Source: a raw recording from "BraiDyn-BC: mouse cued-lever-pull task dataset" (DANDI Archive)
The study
Water-restricted, head-fixed mice learn over 15 sessions to pull a lever with the right forelimb within 1 s of a tone and hold it for a water drop, while the whole dorsal cortex is imaged through the intact skull.

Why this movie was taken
It is one of many recordings collected to link cortex-wide activity with movement and learning; it was not chosen for its content and may be uneventful. Male VGluT1-Cre::Ai162 mouse VG1-GC#117, training day 6. GCaMP6s in excitatory neurons reports population calcium, not single cells. Left panel: blue-excited fluorescence, fixed contrast. Right panel: blue minus violet dF/F (brighter = more active; -4.4% to +29.5%) against each pixel's 25th percentile in the clip; some blood-flow signal may remain on vessels. Olfactory bulbs top, visual cortex bottom, left hemisphere left. 199 frames, 0 to 59.4 s, about 0.3 s apart, each averaging 9 raw frames, so fast events are blurred. No scale. Tones (0.2 s): 3.8 and 53.1 s (pull too short, no water), 57.9 s (successful; water 58.1 s). Other pulls, without a tone, start about every 1 to 5 s from 7.3 to 48.7 s; lick contacts accompany most pulls.

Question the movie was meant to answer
Does activity across the dorsal cortex change around tones, pulls, licks and water, and if so where and when?

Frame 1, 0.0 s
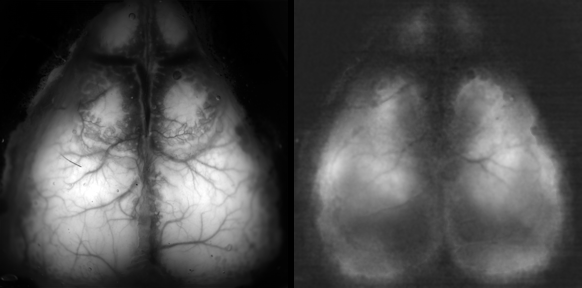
The excitatory neurons of the whole dorsal cortex are on view here, both hemispheres seen through intact bone, from the olfactory bulbs past frontal motor and parietal somatosensory areas to visual cortex. When these neurons fire, calcium enters and GCaMP6s brightens within a fraction of a second, then fades more slowly, so each patch sums many cell bodies and their neuropil. In a lever task, auditory input has to recruit motor cortex to drive the forelimb; the right limb is controlled mainly by the left hemisphere, while touch, licking and water feed back into somatosensory areas. The recording asks whether tones, pulls and water shift this activity on day 6, when learning is probably incomplete.

Before the first tone, the cortex is already active. Sensorimotor cortex is well above its low-activity reference on both sides, strongest in the parietal limb and trunk region and along the lateral margin, probably face and whisker cortex. Midline cortex and a band in front of visual cortex stay quieter, and the posterior visual edge is intermediate. This near-symmetry suggests a shared state, perhaps spontaneous movement or arousal, rather than a one-limb command. The dark branching lines are vessels, where absorption by blood can distort the calcium signal.

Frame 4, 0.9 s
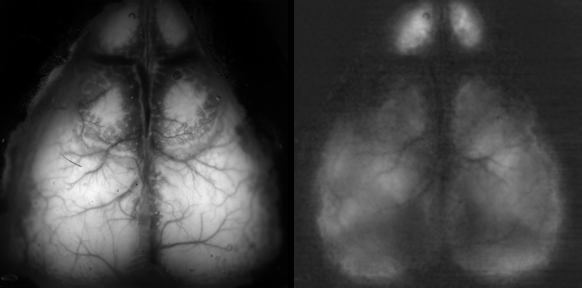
The olfactory bulbs switch on while sensorimotor cortex quiets, so the two are moving in opposite directions. Both bulbs rise together from about 3% to 13% above reference, climbing steadily until they are the most active tissue in view. The signal there probably comes from mitral and tufted cells, VGluT1-expressing output neurons excited by olfactory nerve input. A sniffing bout or a whiff of odour could drive this, though breathing was not recorded here.

Over the same 0.9 s, frontal motor and lateral face or whisker cortex lose about half of their earlier signal, falling fastest after 0.3 s. Medial parietal limb and trunk cortex fades more slowly, especially on the left, while the posterior visual edge changes little. This decline fits neurons ceasing to fire as GCaMP6s calcium signals decay, perhaps at the end of a movement. No tone or pull is logged yet, but the log starts with the clip, so a pull just before it cannot be excluded. Later task responses must be judged against this background.

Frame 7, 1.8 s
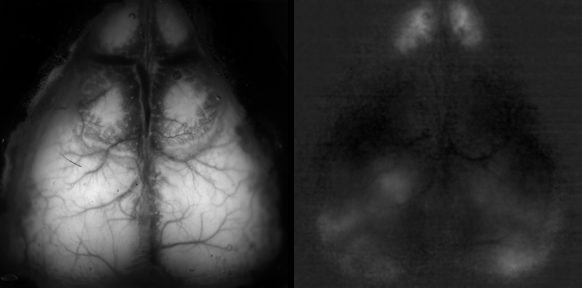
Most of the dorsal cortex drops into a quiet state, shutting down from front to back. Anterolateral frontal cortex on both sides is already below its low-activity reference by 1.2 s, and the dark zone then spreads back into lateral sensorimotor cortex by 1.8 s. The steep early fall fits excitatory neurons losing a shared drive, perhaps as movement or arousal ebbs, with GCaMP6s decay smoothing the end. A delayed blood-volume change could deepen the dip.

Silencing is uneven. A compact patch in left medial parietal cortex, probably hindlimb or trunk area, fades slowly and outlasts its right counterpart, while right posterior visual cortex holds its signal as its surroundings darken. These islands suggest local activity persisting after the bilateral state collapses; with no tone or logged pull, their one-sidedness cannot be read as a forelimb command.

The olfactory bulbs dim gradually but remain the most active tissue, so their drive is waning separately from the cortex.

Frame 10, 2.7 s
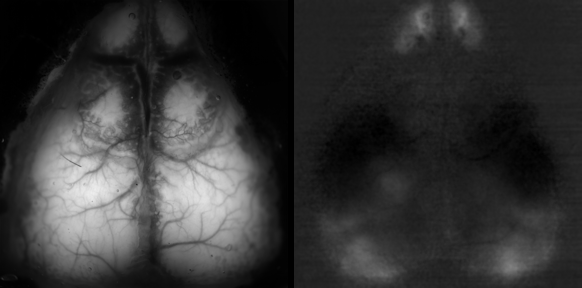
Activity is shifting backward: sensorimotor cortex falls into a deeper silence while visual cortex becomes active on both sides. The earlier shutdown was not one smooth collapse, because at 2.1 s frontal and lateral sensorimotor cortex briefly recovers toward reference and the lateral posterior parietal band brightens. Both then fade, and by 2.7 s lateral sensorimotor cortex sinks well below reference almost symmetrically. A brief burst of shared excitation followed by its withdrawal would fit. The last drop takes about 0.3 s, which favours neurons falling silent over slow blood-volume change alone, though blood may deepen it.

Left visual cortex climbs steadily until it roughly matches the right, so the earlier one-sidedness there was a difference in timing. Callosal or shared thalamic drive could link the two, but no visual stimulus is logged. The left medial parietal patch keeps fading. The olfactory bulbs rise again with the brief burst, from about 7% to 10% by 2.4 s, then lose half of that by 2.7 s, as a fresh sniff would explain. The first tone is still to come, so no tone drives any of this.

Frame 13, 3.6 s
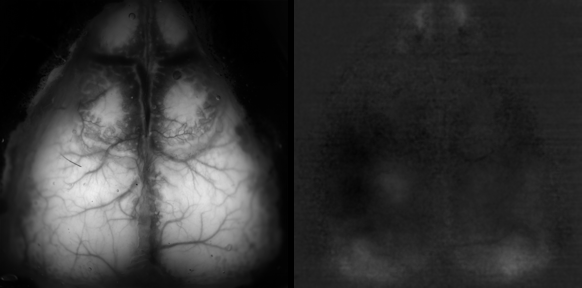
Lateral sensorimotor cortex leaves its deep silence, and the right hemisphere recovers first. The trough holds on both sides through 3.0 s, then lifts sharply by 3.3 s. By 3.6 s the right side is almost back to reference while left lateral parietal cortex, probably face or whisker area, stays below it. Renewed excitatory firing probably drives the rebound, although returning blood volume could contribute, and the left lag may reflect a weaker input or slower blood clearance there. The rise begins before the 3.8 s tone, so it is not an auditory response, though averaging might let the latest frame include the tone's onset.

Left medial parietal cortex keeps its small active patch, so its earlier fading has largely stalled. Visual cortex loses signal gradually on both sides, suggesting that its shared drive is waning. The olfactory bulbs hold nearly steady until 3.3 s and then drop together by 3.6 s, consistent with their bilateral input ending. Most of the cortex thus meets the tone near its low-activity reference.

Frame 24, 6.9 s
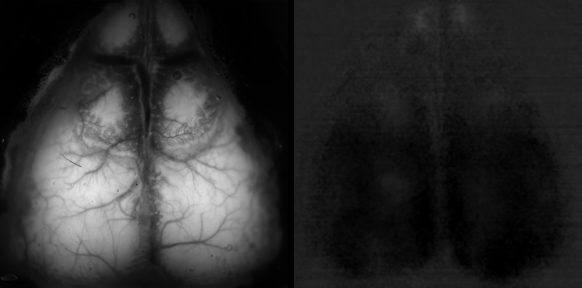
The cortex produces a broad, bilateral wave of excitation on the tone trial, but it starts with the pull rather than with the sound. In the first 0.3 s after the 3.8 s tone no region rises clearly. At 4.2 s, as the lever begins to move, parietal and lateral cortex lift on both sides, and the bright sagittal sinus and its branches probably reflect brain movement or blood change rather than neurons. Limb and lateral face or whisker cortex lead through 4.5 s, frontal motor cortex stays about half as strong, and limb and trunk areas peak near 5.4 s, while medial cortex in front of visual areas stays quieter. This fits the pull, body movement, licking from 4.5 s and arousal, with no sign of a separate auditory response in this one trial.

The olfactory bulbs follow, still near reference at 4.8 s but strongly active by 5.4 to 5.7 s, perhaps from sniffing. Frontal cortex then shuts down first, and the left medial parietal patch again outlasts its right counterpart. That patch also persisted before the tone, so it is not evidence of a right-forelimb command. By 6.9 s silence has spread to visual cortex while frontal areas recover, repeating the earlier front-to-back shutdown; blood volume may deepen it.

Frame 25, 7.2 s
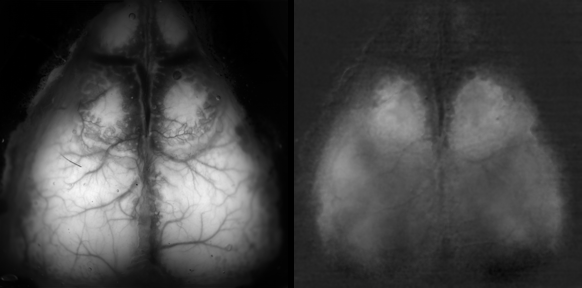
Frontal motor cortex and lateral face or whisker cortex switch on together in both hemispheres, ending the silence within about 0.3 s. Excitatory neurons there go from at or below reference to as much as 14% above it, strongest in the frontal areas and left lateral cortex. Medial parietal cortex rises less, and the left medial patch no longer stands out. Posterior visual cortex lags, and its right edge is still below reference. So rapid a rise points to a surge of firing rather than slow blood-volume change.

An untoned pull is logged at 7.3 s, within the time this frame averages, so preparation and first movement cannot be separated. The lick sensor is touched only from 7.5 s, so tongue contact did not start it. With no tone, sound cannot be required, which supports movement or arousal as a main driver of the earlier wave. Left lateral cortex is nearly twice as active as the right, and left frontal cortex slightly more, as right-forelimb control might predict, but both hemispheres take part, so posture or facial movement probably contributes. The olfactory bulbs stay near reference, so they are not part of this initial burst.

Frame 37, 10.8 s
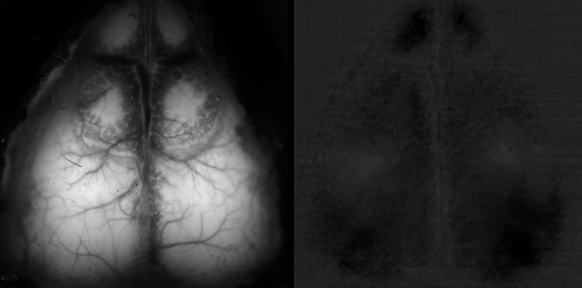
The untoned pull recruits nearly the whole dorsal cortex, and far more strongly than the tone trial did. At 7.5 s, early in the 7.3 to 7.7 s pull, excitation has spread from frontal motor and lateral face or whisker cortex into parietal, retrosplenial and visual cortex. Frontal neurons reach about 19% above reference, against 8% on the tone trial, where limb and lateral cortex led instead. So a strong wave needs no tone, and two pulls can start in different cortical orders. By 7.8 s frontal signal is already falling while left limb and lateral cortex stay ahead of the right, and by 8.4 s parietal limb and trunk cortex is the main activity on both sides, slightly more on the left. That order fits motor drive followed by body feedback, though licking or postural movement could contribute. The olfactory bulbs again join late, from about 8.1 s, perhaps through sniffing.

Silence then follows front to back: frontal and lateral cortex are below reference by 9.0 s, and most of the dorsal cortex by 9.6 s, probably with some blood-volume contribution. Frontal areas recover by 10.2 s, before posterior cortex. By 10.8 s only faint parietal activity remains, and the bulbs and posterolateral cortex, especially on the right, are still low.

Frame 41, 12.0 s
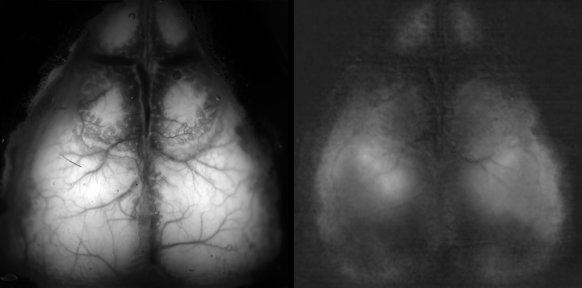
The cortex enters another bilateral wave with a pull logged from 11.0 s, but this time parietal limb cortex leads rather than frontal motor cortex. At 11.1 s excitatory neurons in forelimb and hindlimb cortex are 5 to 8% above reference on both sides while frontal areas reach only about 2%; the bright sagittal sinus at that moment probably reflects brain movement or blood change. By 11.4 s activity includes frontal and lateral face or whisker cortex. An early parietal rise fits limb or body feedback at movement onset, before the first lick contact at 11.3 s. It repeats the order of the tone trial, so the frontal-first order at 7.2 s is not fixed.

By 12.0 s, after the lever is released at 11.6 s, frontal cortex begins to fade on both sides while left parietal activity sharpens into two foci, probably forelimb and, more medially, hindlimb or trunk cortex. The right stays more diffuse. This left bias fits right-limb feedback, although the medial focus also appeared without a pull. The olfactory bulbs again join late, and medial cortex in front of visual areas stays quieter.

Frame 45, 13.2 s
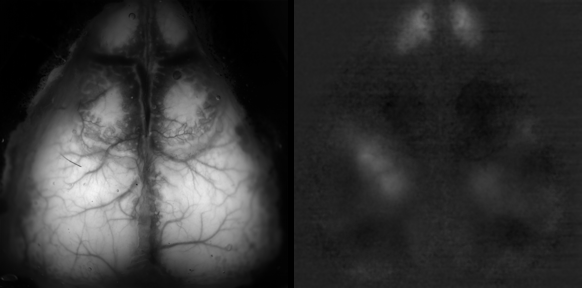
The wave collapses from front to back, but left limb cortex stays active well after its surroundings. Frontal activity wanes first and sinks below reference on both sides by 13.2 s, deepest on the right. Lateral face or whisker cortex and the broad right parietal field fade more gradually through 12.9 s, then drop sharply, consistent with withdrawal of a shared drive, perhaps deepened by blood volume.

Both left foci persist. They are about equal at 12.0 s; the medial one is briefly brighter at 12.3 s, then falls faster, so by 12.9 s the probable forelimb focus slightly exceeds it. On the right, only a faint mirror of the medial focus and a weak anterolateral spot remain. The lever was released at 11.6 s, so this lingering left forelimb signal is not feedback from the pull itself; continued right-paw movement or posture would fit its one-sidedness, though slow local decay could look the same.

The olfactory bulbs climb to a peak around 12.6 to 12.9 s as cortex quiets, then start dimming, so their drive again trails the cortical wave.

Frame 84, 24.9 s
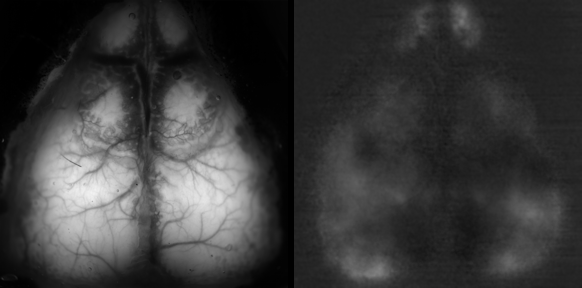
The cortex keeps running full waves without a tone, one with each logged pull at 15.5, 19.6 and 22.8 s, although how they end varies. Activity from the 19.6 s pull dies away by 21.6 s, leaving paired foci in lateral visual cortex. By 22.2 s frontal cortex is recovering while posterior cortex is at its lowest. At 22.8 s, as the lever moves, the sagittal sinus and its branches brighten and limb and lateral activity begins, as in the 4.2 and 11.1 s waves; the vessel signal probably marks brain movement or blood change with the body movement.

Frontal, parietal and lateral neurons then surge on both sides by 23.1 s. Left limb cortex peaks near 24.0 s, clearly above the right (about 20% against 12%) while frontal areas fade, which fits right-forelimb feedback. The bulbs again join late, from 23.4 s.

The right limb signal is nearly gone by 24.6 s, while the left is still falling. By 24.9 s the left forelimb region keeps only about a tenth of its peak, so its persistence at 13.2 s was not a fixed slow local decay. The posterior visual edges stay active and right posterolateral cortex brightens again, perhaps through separate visual or arousal-related drive.

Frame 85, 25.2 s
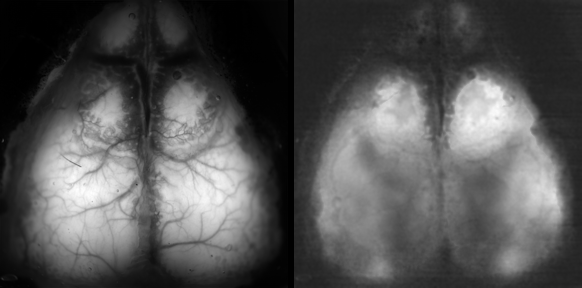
Frontal motor cortex fires again in both hemispheres within about 0.3 s, only moments after the last wave collapsed, and a brief untoned pull is logged at 25.3 to 25.5 s, within this frame. Excitatory neurons there jump from near reference to 20% above it on the left and 24% on the right, the strongest frontal signal so far, and lateral face or whisker cortex rises with them. Quiet cortex can therefore be re-recruited almost at once, and so rapid a rise favours a surge of firing over slow blood-volume change.

Parietal limb cortex rises much less, leaving a quieter zone on both sides, so this repeats the frontal-first order of 7.2 s rather than the limb-led start seen at 4.2, 11.1 and 22.8 s. That fits motor preparation or movement onset before strong limb feedback. Facial movement could also contribute, although lick contact starts only at 25.4 s.

Right frontal and lateral cortex are stronger this time, so the left bias at 7.2 s was not a dependable right-forelimb signature. Paired posterior visual foci stay active, while the olfactory bulbs dim, again outside the initial burst.

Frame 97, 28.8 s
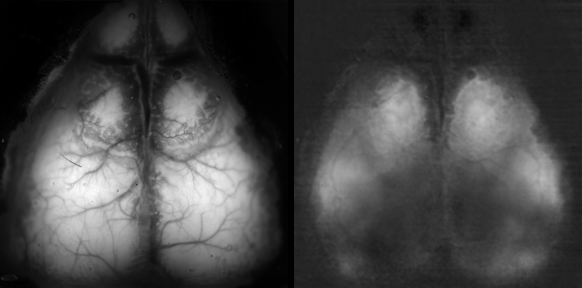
The frontal burst completes a full cycle and then starts another, this time before the lever moves. By 25.8 s, after the pull that ended at 25.5 s, excitation has moved from frontal motor cortex into a compact parietal focus on each side, which fits body feedback after movement onset. These foci outlast frontal activity through 26.4 s, with the left slightly stronger. Their pairing suggests hindlimb or trunk engagement, perhaps bracing, more than right-forelimb feedback alone.

The olfactory bulbs again trail, with a modest peak at 26.4 s, and fall below reference by 27.3 s. Silence is deepest in lateral frontal and sensorimotor cortex at 27.0 s, especially on the right, then in posterior visual cortex at 27.6 s, possibly deepened by blood volume.

Near-reference activity at 28.2 s, with visual foci strongest on the right, gives way at 28.5 s to bilateral frontal and lateral face or whisker firing, already 8 to 10% above reference. The next pull is logged at 28.9 s and lick contact at 29.0 s, so this rise precedes lever movement and fits motor preparation, or a facial or postural movement leading into the pull. By 28.8 s it has nearly doubled while medial parietal cortex stays quiet.

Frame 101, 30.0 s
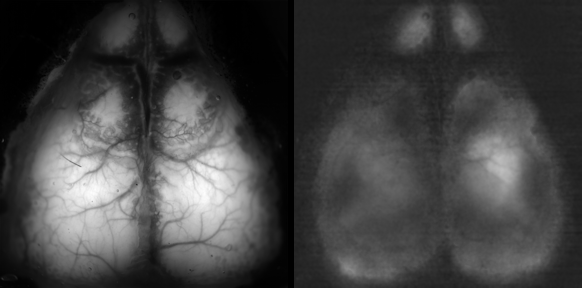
Sensorimotor activity again passes from frontal motor to parietal limb cortex, but this time the cycle ends in the right hemisphere. Frontal neurons lose about 40% of their signal by 29.1 s and more than half by 29.4 s as parietal activity builds, while left lateral face or whisker cortex outlasts its right partner through 29.4 s. Paired parietal foci, probably hindlimb or trunk with neighbouring forelimb cortex, then strengthen until 29.7 s.

By 30.0 s, after the 28.9 to 29.3 s pull has ended, the left focus has faded, whereas right activity intensifies and extends anterolaterally into probable forelimb cortex, about twice as active as the left and cut by a dark vessel. Body input is crossed, so this suggests feedback from the left forelimb, perhaps bracing, grooming or another paw movement, rather than from the lever limb. Opposite lateralisation in otherwise similar waves means that limb dominance varies between movements.

The olfactory bulbs rise late and together, from below reference to strongly active, repeating their trailing pattern. Right visual cortex is strongest at 29.4 s, then falls to roughly half, so that by 30.0 s both posterior edges are moderately active.

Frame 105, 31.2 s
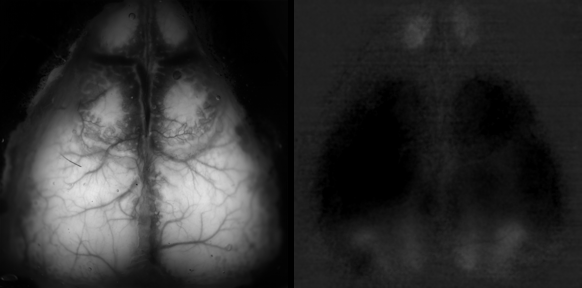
Sensorimotor cortex falls into one of its deepest silences so far, with the left hemisphere going first and furthest. Left parietal neurons have lost most of their signal by 30.3 s, while the right limb focus shrinks to its lateral part, probably forelimb cortex, and lingers until 30.6 s before merging into the quiet background by 31.2 s. This gradual fade fits left-forelimb feedback ending while GCaMP6s calcium decays.

By 31.2 s left sensorimotor cortex lies at the bottom of the display range, at least 4.4% below reference, and right limb cortex 2 to 3% below. Residual calcium could keep the right higher. Delayed blood-volume change after the earlier left lateral activity might also deepen the left trough, so its depth cannot be read as inhibition.

Visual cortex resists the shutdown: its earlier activity declines more slowly than its surroundings, standing out as separate foci by 30.9 s, strongest on the right, and nearly gone by 31.2 s. That suggests partly independent drive. The olfactory bulbs stay active through 30.6 s, then drop sharply together by 30.9 s, so their input again outlasts the cortical wave.

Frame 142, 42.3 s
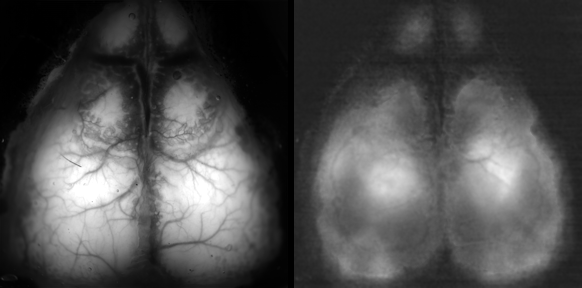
Sensorimotor cortex is still cycling without a tone, in step with pulls at 32.0, 35.7, 37.6 and 41.5 s, and the latest wave is among the broadest so far. After the 37.6 s pull, paired parietal foci strengthen to 38.7 s and then fade, with a right posterolateral band, probably whisker cortex, holding to 39.0 s. A separate burst follows: by 39.6 s frontal cortex and lateral face or whisker cortex are active again, clearly stronger on the right, and collapse by 40.2 s without recruiting limb cortex. No pull is logged there, so frontal and lateral firing does not always lead to a pull or strong limb activity; whisking or facial movement could explain it. The trough near 40.5 s is shallower than at 31.2 s, so its depth varies with each cycle.

A faint, diffuse bilateral rise at 41.4 s, as the lever begins to move, gives way by 42.0 s to strong activity in frontal, parietal and lateral cortex and along the visual edge. By 42.3 s the right leads in probable forelimb cortex and the left in the more medial hindlimb or trunk focus, as frontal signal eases. This fits a movement engaging both sides of the body, perhaps a pull with bracing, plus arousal. The olfactory bulbs, below reference at 41.4 s, are only beginning to rise, again trailing cortex.

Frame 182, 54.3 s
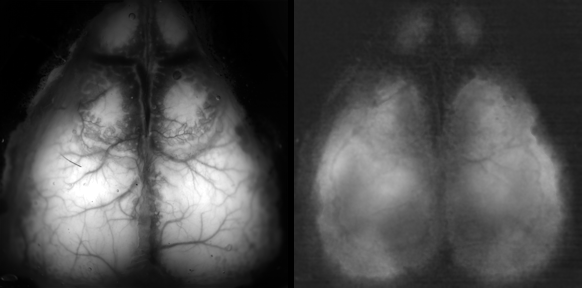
The second tone meets a quiet sensorimotor cortex, and again the large wave starts with the pull rather than with the sound. Earlier, from 50.7 to 51.3 s, left posterolateral cortex and both olfactory bulbs are active with no pull logged, so the bulbs do not need a sensorimotor wave. Before the 53.1 s tone, lateral parietal neurons sit below reference while frontal and posterior visual foci recover by 52.8 s, so that frontal activity is not tone-evoked.

Paired strips flanking the midline, probably retrosplenial cortex, rise from about 3% to 5% in the frame that holds the tone and to 6% by 53.4 s, beside a darker sinus that favours tissue over vessel signal. Sound may contribute, but the rise was under way before the tone and similar strips stood out without one near 18.6 and 40.2 s; arousal or preparation could explain it.

The lever moves at 53.5 s, and by 53.7 s frontal, limb and lateral face or whisker cortex are strongly active on both sides, with the sinus brightening as in earlier pulls. That fits the short pull, licking and arousal. No water came, so reward is not needed. By 54.3 s left limb cortex exceeds the right, consistent with right-forelimb feedback. The olfactory bulbs, below reference at 53.4 s, again rise late.

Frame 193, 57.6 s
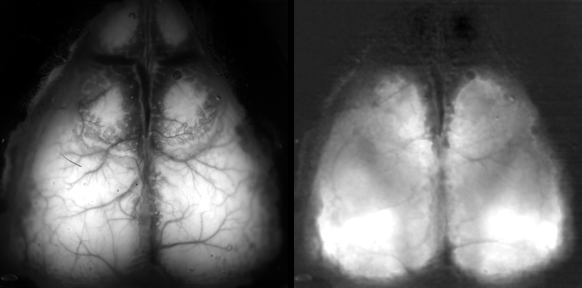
The excitatory network first settles after the unrewarded pull, then erupts almost everywhere at once in the strongest cortical activity described so far. By 55.2 s firing contracts to paired medial parietal foci, probably hindlimb or trunk, stronger on the left; they linger to 56.4 s while the bulbs stay active, repeating the earlier ending.

Frontal and lateral cortex recover weakly by 56.7 s, left side first, and by 57.0 s paired posterior visual and retrosplenial patches join. The surge begins at 57.3 s and doubles by 57.6 s. Unlike earlier waves, its peak lies in posterolateral cortex, probably lateral visual and neighbouring association areas, where the signal reaches the display ceiling. Medial frontal cortex is also strong, but the olfactory bulbs are below reference, so this is not a general change in light.

The surge precedes the 57.9 s tone and water, so neither explains its onset. Load-sensor movement from 56 to 58 s is among the lowest of the clip, which argues against a large startle. Sudden arousal, preparation for a pull or an unlogged visual stimulus could. Interictal-like discharges occur in some GCaMP6 lines, but those recur above 0.1 Hz and are usually largest in anterolateral cortex [PMC5604087], so one posterior event is a poor match.

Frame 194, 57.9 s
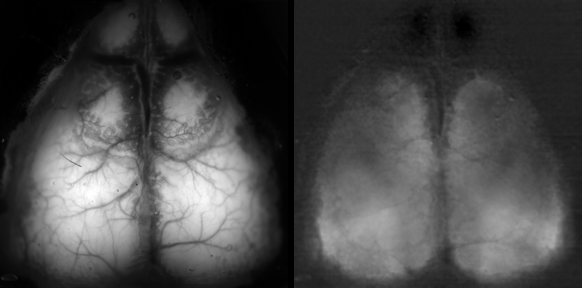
The near-synchronous burst ends almost as abruptly as it began: excitatory neurons across both hemispheres lose about half of their signal within 0.3 s, without the front-to-back shutdown seen after most earlier waves. Posterolateral cortex falls from the display ceiling to about 14% above reference but stays strongest, especially along its outer edge, while medial frontal and midline cortex remain modestly raised. Right lateral sensorimotor cortex is closest to reference. Much of the burst's pattern survives at lower amplitude, which fits GCaMP6s signal decaying after a brief shared volley rather than a new area taking over.

That brevity alone does not mark the burst as interictal-like; a visual or arousal-related volley would decay the same way. The olfactory bulbs sink further below reference, most on the right, so they have not yet joined. The tone at 57.9 s, the pull at 58.0 s and the water at 58.1 s all fall within this frame, on a falling background, so residual activity at the probable auditory edge cannot be credited to sound. Only about 0.1 s separates tone and pull, against 0.4 s on the two earlier tone trials, so this pull was probably already being prepared, perhaps during the burst.

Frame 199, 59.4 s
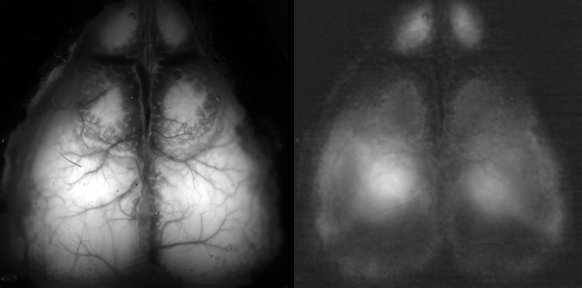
The successful trial recruits the usual sensorimotor wave, which narrows to limb cortex and is strongest on the left. The preceding burst has mostly faded by 58.2 s, leaving diffuse activity of 5 to 10% just after the tone and water, with the pull already under way. Frontal motor, parietal limb and lateral face or whisker neurons then rise on both sides by 58.5 s, a separate recruitment that leaves visual cortex quiet. Pulling and licking, both logged until 58.8 s, probably drive it.

Frontal and lateral activity peaks near 58.5 to 58.8 s and wanes, while the left parietal focus intensifies, first reaching anterolaterally and then contracting medially by 59.4 s, 0.6 s after the lever is released. This fits delayed right-forelimb feedback from the pull and release, but the smaller right partner and the medial centre suggest trunk or hindlimb bracing too.

The olfactory bulbs recover from below reference and brighten most at 59.4 s, again trailing cortex. Similar waves followed unrewarded and untoned pulls, so no distinct water signal can be isolated, and the recording ends before this wave subsides.

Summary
Excitatory neurons of the dorsal cortex alternate between bilateral waves and quiet, seen as GCaMP6s calcium. Nearly every large wave after the first tone accompanies a logged lever pull. In most pulls (for example 4.2, 11.0, 22.8, 53.5 s) limb, lateral face or whisker and frontal cortex rise together as the lever moves, limb cortex becomes strongest, and it peaks about 1 s later. In four of 17 pulls (7.3, 25.3, 28.9, 45.2 s) frontal and lateral cortex clearly fire first, and at 28.5 s they do so before the lever moves. The medial limb focus, probably hindlimb or trunk, is higher on the left in all but one pull, while the forelimb focus sometimes favours the right (30.0, 42.0 s). Waves often end from front to back and dip below reference (6.9, 31.2 s), perhaps deepened by blood volume. The olfactory bulbs peak 1 to 2 s after each pull begins. Two events differ: a right-biased frontal and lateral burst at 39.6 s without a pull, and a brief posterolateral burst at 57.6 s.

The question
The movie answers this largely for pulls. Cortex-wide waves start with the pull, not the tone: after the 3.8 s tone nothing clear rises until the lever moves at 4.2 s, and after the 53.1 s tone sensorimotor cortex waits for the pull at 53.5 s. Untoned, unrewarded pulls give similar waves, so movement and arousal explain them best. Lick contacts usually begin 0.1 to 0.3 s after the pull, so tongue contact does not start these waves, but licking cannot be separated from their later part. Sound is unresolved: retrosplenial cortex rises around the 53.1 s tone, but the rise began before it and similar strips appear without tones (18.6, 40.2 s). In another mouse that ignored 12 tones and did not pull, the average posterior rise after the tone was too variable to confirm. Water is also unresolved: one reward, 0.1 s after pull onset and on the tail of the 57.6 s burst. Three tones on one day say nothing about learning.

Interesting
1. The posterolateral burst starts at 57.3 s, peaks at 57.6 s and halves within 0.3 s. It precedes the tone, comes while little body movement is recorded, and leads a pull that follows the tone by only 0.1 s. A day 14 clip of this mouse shows posterior visual flashes about 0.4 s before two pulls, and its pre-training rest clip shows one without a pull, so arousal, an unlogged visual stimulus or pull preparation are plausible. An interictal-like discharge is less so, since those described recur above 0.1 Hz and are usually largest in anterolateral cortex [PMC5604087]. My confidence is high that it is distinct and low in its cause. Full-rate frames, electrocorticography, and video of eyes and room light would help.

2. The olfactory bulbs trail cortex by about 0.6 to 0.9 s, and the day 14 clip of this mouse gives a similar lag. They also rise without a wave or pull (50.7 to 51.3 s), so they are not simply driven by it. Movement or licking may trigger sniffing. I am confident of the delay, less so of sniffing. Respiration recording, with nostril occlusion, could test it.

3. The left medial limb focus exceeds the right by about a fifth at high activity, against less than a tenth in the pre-training rest clip, as right-limb pulling predicts. Confidence is moderate, because the clips are single minutes and the forelimb focus is less consistent. Paw tracking and many pulls per session would test it.

